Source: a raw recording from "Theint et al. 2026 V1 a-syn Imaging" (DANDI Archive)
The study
The authors inject primary visual cortex (V1) of Thy1-jRGECO1a mice with alpha-synuclein pre-formed fibrils, which seed aggregates like those of Lewy body dementias, or with a control solution, and image the awake mice through a cranial window over the following months, during rest and visual stimulation.

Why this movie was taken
It is one of many recordings collected to compare neuronal activity between treatments and times; nobody chose it for what it shows. Mouse 408, awake and head-fixed before a black screen with no visual stimulus, 4 months after injection; fibrils or control is not stated. Two-photon imaging of upper-layer V1, exact depth not given. Left: fluorescence of the red calcium indicator jRGECO1a, brighter when neurons and their processes fire; it does not report aggregates. Right: the same field as rise above each pixel's 30th percentile, black 0% to white +60%; faint flickering grain is photon noise. Pixels 1.1 µm, each panel about 410 µm wide. Clip 0 to 59.6 s, 150 frames, 0.4 s apart, each averaging 4 raw frames (10 per second), so brief events are blurred. Frames are rigidly aligned; motion in depth and bleaching are not corrected. The clip is an excerpt of a 3000-frame recording.

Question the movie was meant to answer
How much spontaneous activity do V1 neurons show, where in the field, and when?

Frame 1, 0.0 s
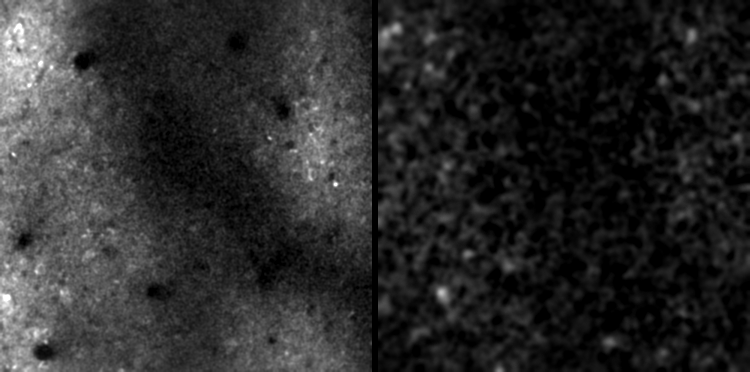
This is upper-layer primary visual cortex in an awake mouse, where excitatory neurons sit in neuropil, a dense felt of dendrites, axons and synapses. In Thy1-jRGECO1a mice the sensor is mainly in pyramidal neurons (PMC6181368): spikes open voltage-gated calcium channels, calcium binds the sensor, and its fluorescence rises quickly, then halves within about 110 to 180 ms after a response in anaesthetised mice of these lines (PMC6181368). Most of the baseline signal here is diffuse neuropil, with few clear cell bodies. The small round voids are probably blood vessels cut crosswise, and the broad dim diagonal band is probably the shadow of a larger surface vessel, so weak signals there could be missed. Steady bright specks may be processes, or sensor trapped in lysosomes, as reported for these mice (PMC6181368).

With no visual stimulus, firing must come from recurrent cortical, thalamic and arousal-related input. The recording asks how much of it there is; alpha-synuclein aggregates could alter it by disturbing synapses, but this mouse's treatment is unknown and aggregates are not visible.

At this moment few neurons are firing. One compact, roughly soma-sized site in the lower left is clearly above its baseline, probably a neuron or thick dendrite that has just fired, with weaker spots nearby and at the upper left edge. The neuropil is weakly raised, by about 3 to 6% and most on the left, which would fit mild activity shared among many fine processes.

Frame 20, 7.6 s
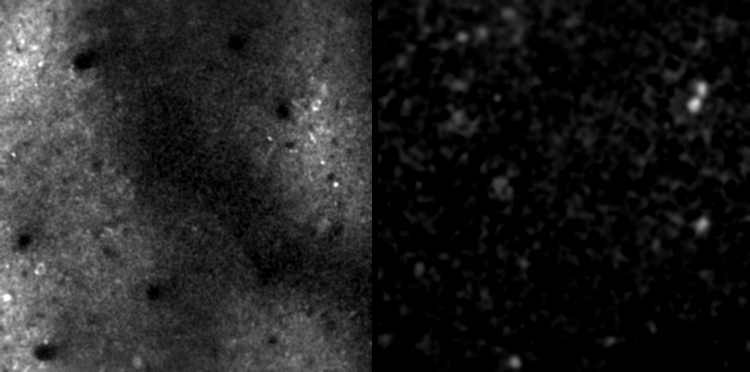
A shared burst sweeps most neurons' surroundings at 1.2 to 2.0 s, then individual neurons fire in scattered trains, with no wave crossing the field. After a quiet frame at 0.4 s, the neuropil rises by about 9 to 12% in the upper left and upper right within one frame at 1.2 s, while a right-hand cell and two left-hand cells light up. By 1.6 s about eight separate sites are active on both sides of the vessel shadow. Shared input, perhaps arousal-related, could depolarise many processes and push these few cells past threshold.

The neuropil is nearly back to baseline by 2.4 s, but some neurons keep firing. An upper-right neuron stays bright from 1.6 to 3.6 s, far longer than the sensor's decay after one burst, so it is probably spiking repeatedly. It is weaker at 4.0 s, strong again at 5.2 to 6.0 s, nearly at baseline at 6.4 s and raised at 7.6 s, now with a neighbour about 20 µm away. A left-hand neuron fires from 1.6 to 2.8 s and a lower-left one joins at 2.4 to 2.8 s. The re-firing pair may share recurrent input, though one pairing cannot show a connection.

Several active sites appear as small rings, as expected of cell bodies whose nucleus excludes the sensor, so somata hidden in the neuropil at rest become visible when they fire.

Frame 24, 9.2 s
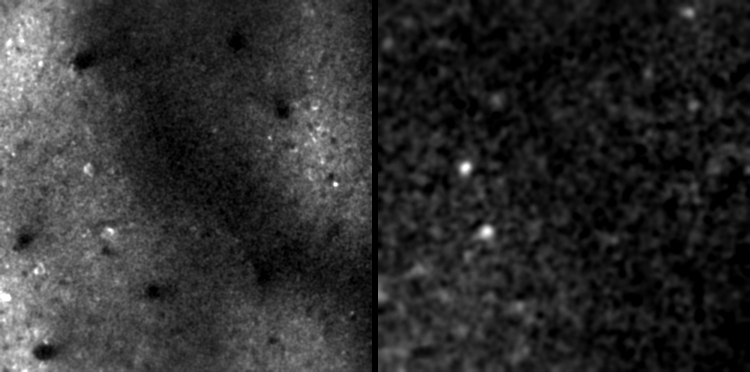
The network passes through a lull and then two left-hand neurons fire together. The upper-right pair has already dropped close to baseline by 8.0 s, while a cell at the bottom edge stays raised through 8.0 s and fades at 8.4 s, when almost nothing stands out. At 8.8 s a lower-left site and a few weaker neighbours rise, then largely fade. At 9.2 s two sites about 75 µm apart, left of the vessel shadow, jump within one 0.4 s frame, as expected of spike-driven calcium entry; the upper one shows a soma-like outline in the raw fluorescence.

The neuropil also rises at 9.2 s, by about 10% in the lower left and 5% elsewhere on the left and upper right. The steady specks and vessel outlines keep their pattern, so this is more likely real calcium entry than a change of focus. A shared input could be depolarising many fine processes and pushing these two cells past threshold; whether it persists and recruits more cells will help to test this.

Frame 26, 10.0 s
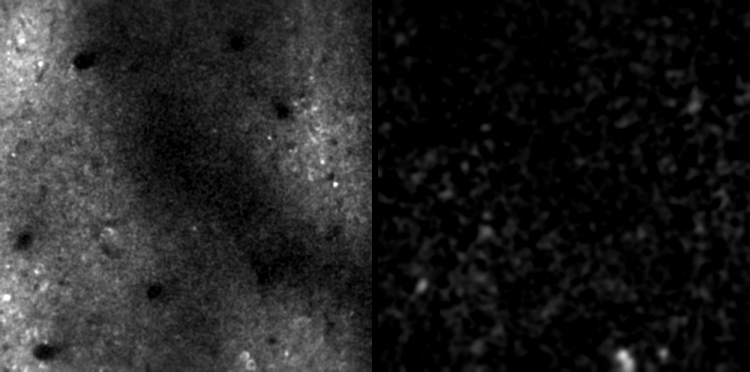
Firing spreads to a few more neurons at 9.6 s, then most of the signal ends by 10.0 s. The two left-hand cells are still raised at 9.6 s, the lower one already dimmer, as a neuron clears calcium after a short burst. They are joined by the upper-right neuron that fired repeatedly earlier and by two touching ring-like somata at the bottom edge, probably active neighbours. The neuropil is now raised on the right as well as the left, by about 6 to 8%, which would fit a brief shared input.

At 10.0 s the neuropil falls to near baseline across the field within one frame, and the upper left-hand soma sinks back into it. In Thy1-jRGECO1a mice the signal can halve in under 200 ms (PMC6181368), so the end of shared firing followed by calcium clearance can account for a loss this fast. Vessel outlines and steady specks keep their place and contrast, which argues against a shift in depth.

The bottom-edge pair stays raised while the surrounding neuropil falls, so at least the upper of these two cells probably keeps firing on its own course.

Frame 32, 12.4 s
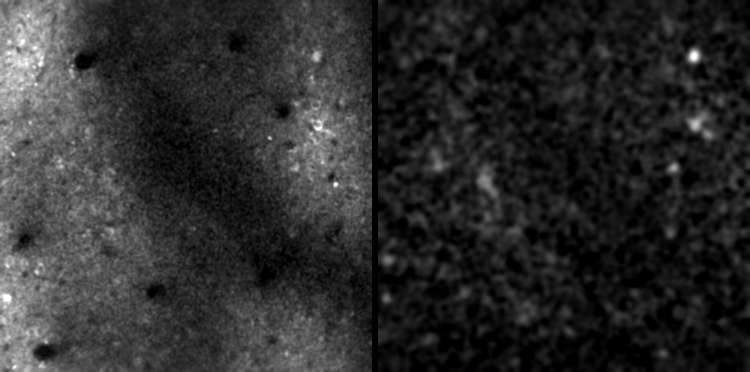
Activity moves from the bottom edge to the upper right, where one neuron fires in a sustained way. The neuropil dips further at 10.4 s and recovers by about 11.2 s, more on the right (about 5 to 8% above baseline) than on the left (about 2%), while most somata stay silent. This could be weak shared input that favours the right side. Of the two bottom-edge cells, only one remains clear at 10.8 s, after about 1.2 s of raised calcium, and it fades by 11.2 s.

The upper-right neuron appears at 11.2 s, about 55 µm above the one that fired repeatedly earlier. It is strongest around 11.6 to 12.0 s and remains bright at 12.4 s. Because this outlasts the rise and decay expected from one short burst, it probably keeps spiking. It looks filled, not ring-like, so the plane may cut the top of its soma or a thick dendrite.

Roughly 75 µm below it, ring-like somata build up from 12.0 s, and by 12.4 s further sites join on both sides of the vessel shadow. The staggered onsets suggest loosely shared input, not a synchronous volley.

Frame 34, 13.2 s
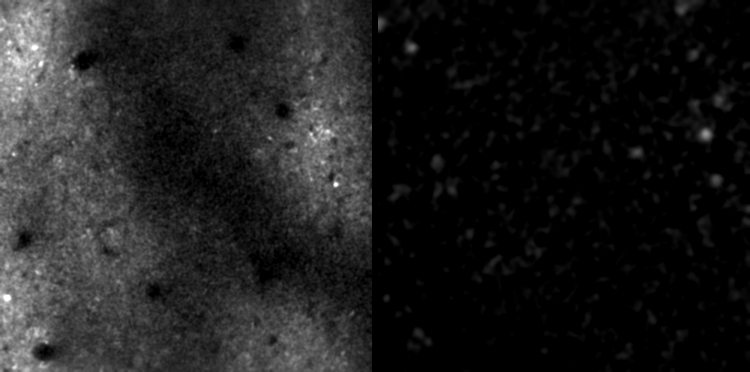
The active group falls silent, and the shared activity around it ends too. At 12.8 s the sustained upper-right neuron drops sharply, as expected if its spike train ends and calcium is cleared, while two other sites flicker up for a single frame. The neuropil loses its rise more fully on the right at first, and by 13.2 s it lies a few percent below baseline across the field. Such a broad, quick fall would fit the loss of shared synaptic drive, with the sensor fast enough to follow it.

The right-hand ring-like somata and the upper-right cell sink back into the neuropil as their signal ends, while vessels and steady specks keep their pattern, so the same tissue probably remains in focus. A faint ring persists in the left half with little rise, and one right-hand soma was still clearly visible at 12.8 s with little rise above its baseline. A visible ring alone is therefore not evidence of firing.

One right-hand site rises at 13.2 s, with a fainter one about 50 µm away, probably weakly firing cells against a quiet background.

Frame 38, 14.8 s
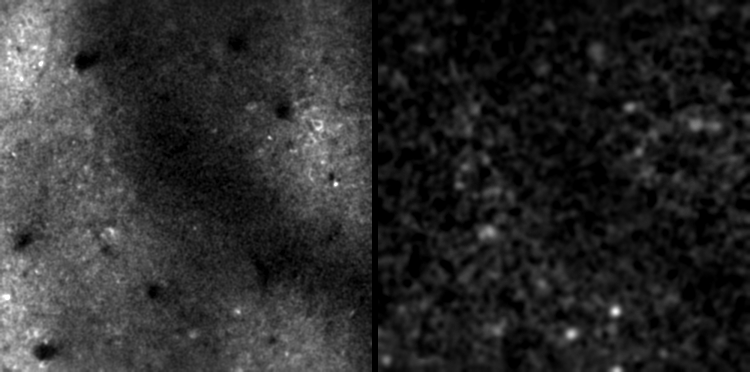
The network returns to sparse, changing activity after the 13.2 s drop. The neuropil recovers across most of the field between 13.6 and 14.0 s, then stays weakly raised, by about 3 to 6%, without growing into a wave. Weak shared input probably sustains it.

The left-half ring-like soma, visible at 13.2 s with almost no rise, is the lower of the two left-hand cells that fired at 9.2 s. It brightens clearly at 14.0 s, dims at 14.4 s and brightens again at 14.8 s. The surrounding neuropil does not follow that sequence, so two short bursts are the best explanation. A site about 40 µm above it is weakly active at 14.0 s and stronger at 14.4 s, so the two do not peak together.

At 14.8 s two compact sites about 55 µm apart near the bottom, and another at the bottom edge, rise within one frame, probably the caps of small somata or dendrites of newly firing cells. A ring-like soma in the upper right, one of those seen at 12.4 s, is also modestly raised and may be firing weakly.

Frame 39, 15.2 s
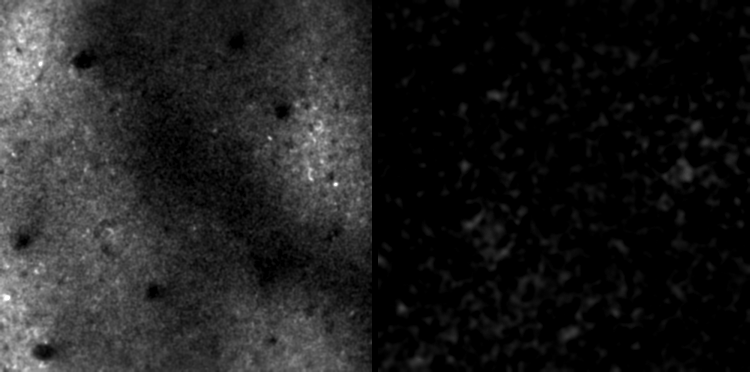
The network's shared activity ends almost everywhere within one 0.4 s frame, and nearly all active cells fall silent with it. The neuropil drops from about 3 to 6% above baseline to about 2 to 4% below it, and the two compact sites near the bottom fall to near baseline. In Thy1-jRGECO1a mice the signal can halve in well under 0.4 s (PMC6181368), so the end of firing and calcium clearance can explain a loss this abrupt.

Vessels, steady specks and the overall tissue pattern are unchanged, so the plane has probably not moved. The upper-right ring-like soma loses its outline because its own signal has ended. A short curved outline on the right stands out weakly against the dim neuropil; it is the thick side of a soma, the right-hand cell that lit up at 1.2 s.

The left-half soma again shows a faint ring with almost no rise, as it did during the 13.2 s lull, which is what this cell looks like at rest. That leaves two short bursts as the best reading of its changes in between. A brief withdrawal of shared excitatory drive is the likely cause of the lull, but behaviour is not shown.

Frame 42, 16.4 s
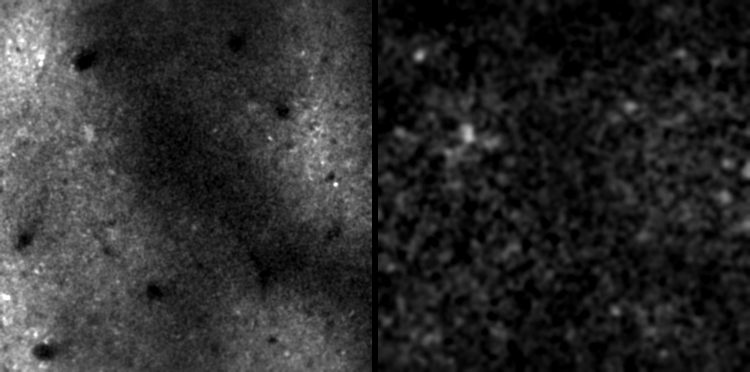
Shared activity returns over about 1.2 s, and several neurons fire as it builds. The neuropil recovers first toward the lower right at 15.6 s, then across most of the field by 16.0 to 16.4 s, reaching about 5 to 7%. Patchy excitatory input could bring different areas back at slightly different times; the uneven return is too small and brief to call a travelling wave.

Against that background, three compact sites in the lower part of the field rise at 15.6 s. One near the bottom, which also fired at 14.8 s, strengthens sharply at 16.0 s, well beyond the local neuropil, as expected of a cell firing a second burst. It is weak by 16.4 s although the neuropil stays raised, which fits the end of its spikes and calcium clearance. The bottom-edge site, also active at 14.8 s, fades sooner.

At 16.4 s a soma left of the vessel shadow appears in raw fluorescence as its signal rises, with weaker sites beside it. It lies about 35 µm above the upper cell that fired at 9.2 s, so it is a different neuron that has probably just fired.

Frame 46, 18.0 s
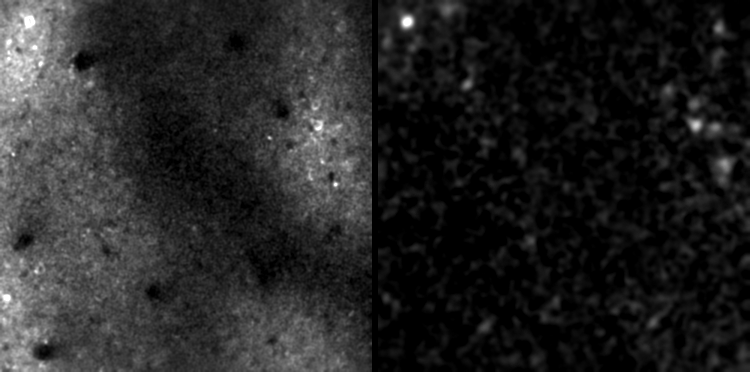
Activity moves from the left soma to a local group of neurons in the upper right, and a separate upper-left neuron starts to fire strongly. The left soma is already weak at 16.8 s as the neuropil subsides with it, as expected when firing ends and calcium is cleared. The crescent-shaped right-hand soma, faint at 15.2 s, brightens at 17.2 and 17.6 s while its surroundings change little, so it is probably firing.

In the upper right, one site peaks at 17.2 s and dims as a ring-like soma and others join at 17.6 s. That ring is the neuron that fired repeatedly in the first seconds. By 18.0 s a cell about 20 µm below it is the strongest, and this one was also active at 12.4 s. Their staggered peaks suggest that neighbours are firing in turn, perhaps with shared local input.

The upper-left neuron is the clearest case: its ring appears at 17.6 s and is bright and filled at 18.0 s, while the neuropil on the left stays near baseline. Continuing spikes that keep adding calcium are the best explanation.

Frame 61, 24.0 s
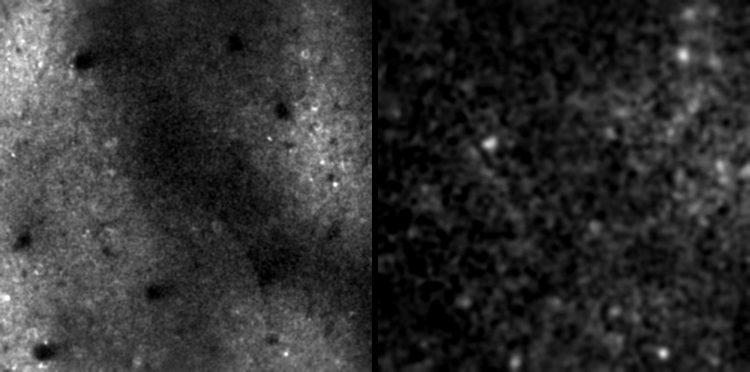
Firing remains sparse and passes between different neurons, with a short multi-cell burst at 22.8 s and a broad neuropil rise on the right at 24.0 s. The upper-left neuron is near baseline by 19.2 s, so its strong burst was brief, and a cell about 40 µm below it is active instead. At 19.2 s a cell at the right edge is also strong. Almost all of this is gone by 20.0 s. At 20.4 s one lower-left neuron fires strongly and alone, and at 20.8 s it is fading as the crescent-shaped right-hand soma is raised.

At 22.0 s the right neuropil is dark while weak sites remain on the left. At 22.8 s an upper-right ring-like neuron and a cell in the upper-left corner fire strongly together, with weaker sites on both sides and a 3 to 6% neuropil rise. Two left-hand somata about 50 µm apart remain active at 23.2 s, both outlined in the raw fluorescence. Neither is clear at 24.0 s, when a different site above them is raised.

The 24.0 s rise is about 13% in the upper right but only about 3% on the left; a compact site is bright there and a ring-like soma is visible nearby. Shared input, perhaps linked to arousal, could raise calcium in many processes at once on that side. Steady specks and vessels hold their pattern, so movement is unlikely to explain it.

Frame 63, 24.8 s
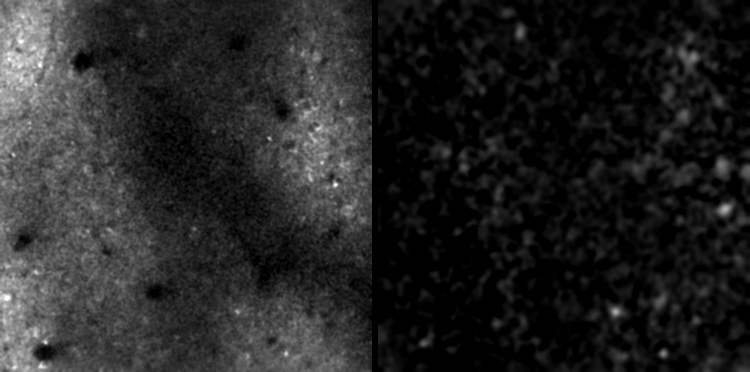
A group of neurons on the right fires together at 24.4 s, then most of the signal ends by 24.8 s. The compact upper-right site strengthens and neighbours appear within about 20 µm, while a soma roughly 70 µm below it and a cell at the right edge jump well above baseline. The neuropil around them, already about 13% up, barely rises further, so spiking in these cells, perhaps through shared local input, explains the change. The left-hand site is already dimming, so its activity follows a separate course.

At 24.8 s the right neuropil falls to about 3% above baseline within one frame, and the left returns to baseline. Vessels and steady specks keep their pattern, so the end of shared drive and rapid calcium clearance explain the fall better than a change of depth. Small ring-like somata remain outlined on the right with little rise, as cells at rest can. One right-hand site and another nearer the bottom hold the signal they had at 24.4 s against this loss, and they are the best candidates for continued firing.

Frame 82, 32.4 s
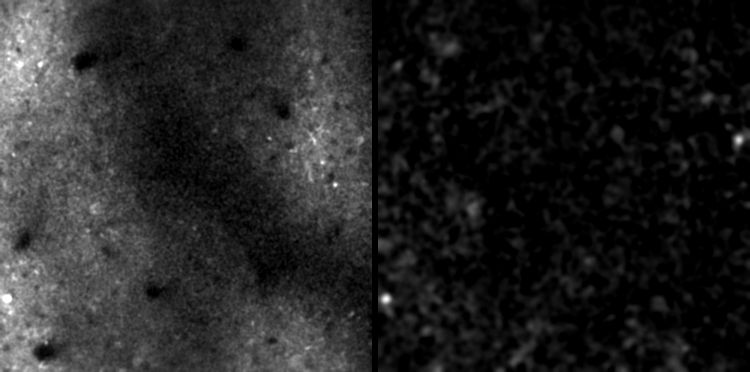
Firing stays sparse and keeps changing hands, with most strong cells now left of the vessel shadow. At 26.0 s two somata about 200 µm apart, on either side of the shadow, are active together, the right one being the crescent-shaped cell. Both are near baseline by 27.2 s, when a compact site about 40 µm from the left one is raised. The crescent-shaped cell fires again by 28.0 s while the neuropil is low. At 28.8 s another left-hand soma is the strongest of all; it far exceeds its neuropil, so spiking is the best explanation. A cell about 75 µm above it follows at 29.2 s, and both are nearly spent by 30.0 s, when a left-edge cell is bright. Each probably fires a brief burst, and this turnover shows no steady direction of spread.

The weak neuropil rise shifts from the upper left at 28.8 s to the lower field by 30.0 to 30.4 s, which patchy input could produce. After a lull at 31.2 s, a right-edge cell and one at the bottom edge fire at 32.0 s, and the right-edge cell is already dimming at 32.4 s. A lower left-edge cell, bright even at rest, rises strongly from 31.6 s and stays raised at 32.4 s. It probably fires a sustained train, since its rise outlasts the sensor's decay after one burst.

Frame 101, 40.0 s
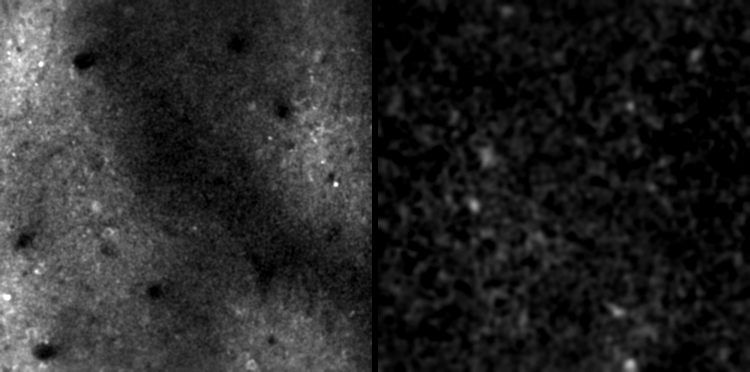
Brief firing keeps passing between neurons, and the most persistent right-hand cell fires repeatedly. By 33.6 s the right-edge site of 32.4 s is gone, the left-edge cell of 30.0 s is bright again, and another cell left of the vessel shadow begins to fire. That second cell is strong again at 34.8 s, with a weaker spot about 25 µm below it, perhaps its dendrite or a neighbour; both are lost by 36.0 s. It rises while the neuropil stays low, so renewed spiking is likely.

On the right, the curved structure is a soma with a thick crescent of cytoplasm around a dim nucleus. It is bright at 33.6 and 34.8 s, weaker at 36.0 s and strong again from 38.4 to 39.2 s. It brightens both when the neuropil is low and, at 36.0 s, when it is high, so it follows its own course. Several separate bursts are therefore the best explanation.

The neuropil rises by about 5 to 8% across the field at 36.0 s, falls within one frame, and rises weakly at 40.0 s, mainly in the lower field. A bottom-edge soma is raised in both periods, and two left-hand somata about 55 µm apart join at 40.0 s. Brief shared input would fit both.

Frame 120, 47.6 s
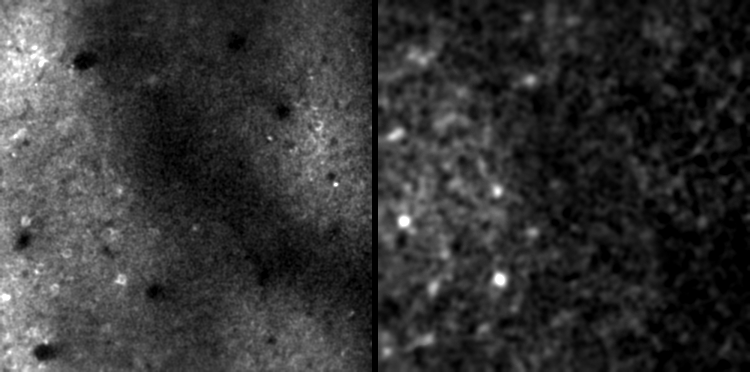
Two shared bursts left of the vessel shadow stand out from sparse firing, the stronger at 47.6 s. The 40.0 s left-hand pair is lost by 41.2 s along with the neuropil signal. The bottom-edge soma also fades, then its touching pair returns at 42.0 to 42.4 s, probably as renewed firing. A soma beside a vessel fires at 42.4 s.

At 42.8 to 43.2 s about ten sites become active, led by two left-hand neurons about 55 µm apart and a cell in the upper-left corner, while the upper-left neuropil rises by about 11%. It is largely over by 43.6 s. The crescent-shaped right-hand soma fires at 44.0 s, and one of the two left-hand neurons is weakly raised again at 45.2 s. At 46.4 s almost nothing stands out.

The left neuropil begins to rise at 47.2 s and reaches about 13% at 47.6 s, against 4% on the right. Two left-hand somata about 125 µm apart rise near the top of the scale, well above the raised neuropil, and many weaker sites join them. Spiking under shared input, perhaps arousal-related, is the best explanation. Newly visible rings are probably somata outlined by their own rising calcium.

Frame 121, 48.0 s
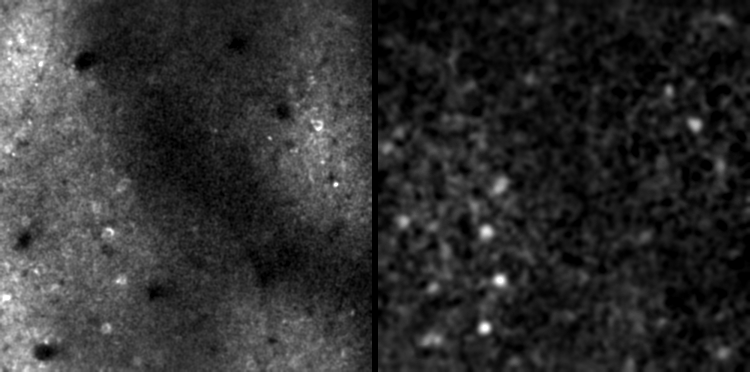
The burst left of the vessel shadow passes to different neurons rather than simply ending. Of the two strongest cells at 47.6 s, the one nearer the left edge dims, while the other stays bright. Two ring-like somata about 55 µm above and below that second cell, only weakly raised in the previous frame, jump to high signal. They brighten while the surrounding neuropil falls, so new spiking is likely, perhaps driven by the same brief input at slightly different times. The upper one is the left-half ring that fired at 9.2 and 14.0 s.

The left neuropil falls from about 13% to 8% above baseline, most in the upper left, where the weaker sites also fade. The shared input is probably ending there. Some small rings seen at 47.6 s sink back as their signal declines, and the crescent-shaped right-hand soma shows only its resting outline.

In the upper right, a soma already faintly outlined at 47.6 s brightens clearly while its neuropil stays low, so it is probably firing.

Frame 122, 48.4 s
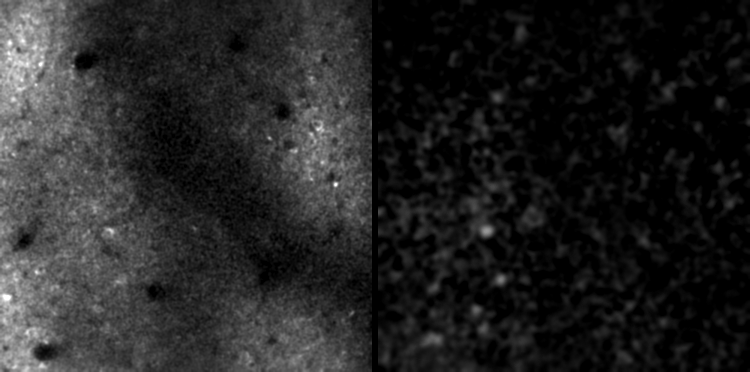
The burst left of the vessel shadow ends within one 0.4 s frame, probably because firing stops and calcium is cleared quickly. The left neuropil falls from about 8% to 2% above baseline and the right returns close to baseline. In Thy1-jRGECO1a mice the signal can halve in under 200 ms (PMC6181368), so this speed needs no other explanation, and the vessels and steady specks keep their pattern. The upper-right soma falls to near baseline while keeping only a weaker outline.

The loss is uneven among the three left-hand cells. The upper one stays clearest, the middle one is weak, and the lowest, among the brightest at 48.0 s, is nearly at baseline with its ring gone. This fits spike trains that end at different times, with the upper cell probably still firing.

The lowest soma was prominent for only one frame, as expected of one short burst with such a fast sensor.

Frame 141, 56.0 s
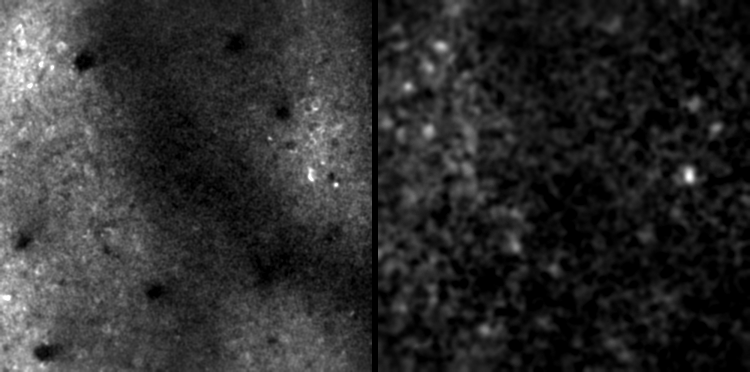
Firing returns to brief turns by different cells, until part of the tissue left of the vessel shadow brightens at 56.0 s. At 49.6 s two left-hand sites about 50 µm apart are weakly active over dark neuropil. The neuropil then fluctuates quickly: it rises across the field at 50.0 s, falls at 50.4 s, and rises in the upper right at 50.8 s along with several compact sites. The left is at its lowest at 51.2 s, and the right rises again at 51.6 s and, lower down, at 52.0 s, where two bottom-edge sites join. Patchy shared input could produce these changes.

After a lull, a left-hand neuron that is barely raised at 53.6 s becomes very bright at 54.8 s while its neuropil stays dark, so spiking is the best explanation. It is the cell that fired at 28.8 s, and it was already weakly active at 52.4 and 53.2 s. The upper of the three cells from 48.4 s is also active from 54.0 to 54.8 s, so both neurons fire repeated bursts.

At 56.0 s the first cell is weaker but still raised, now among several upper-left sites, with the upper-left neuropil about 10% above baseline. Shared input is plausible. The crescent-shaped right-hand soma also fires strongly again, beyond its own neuropil.

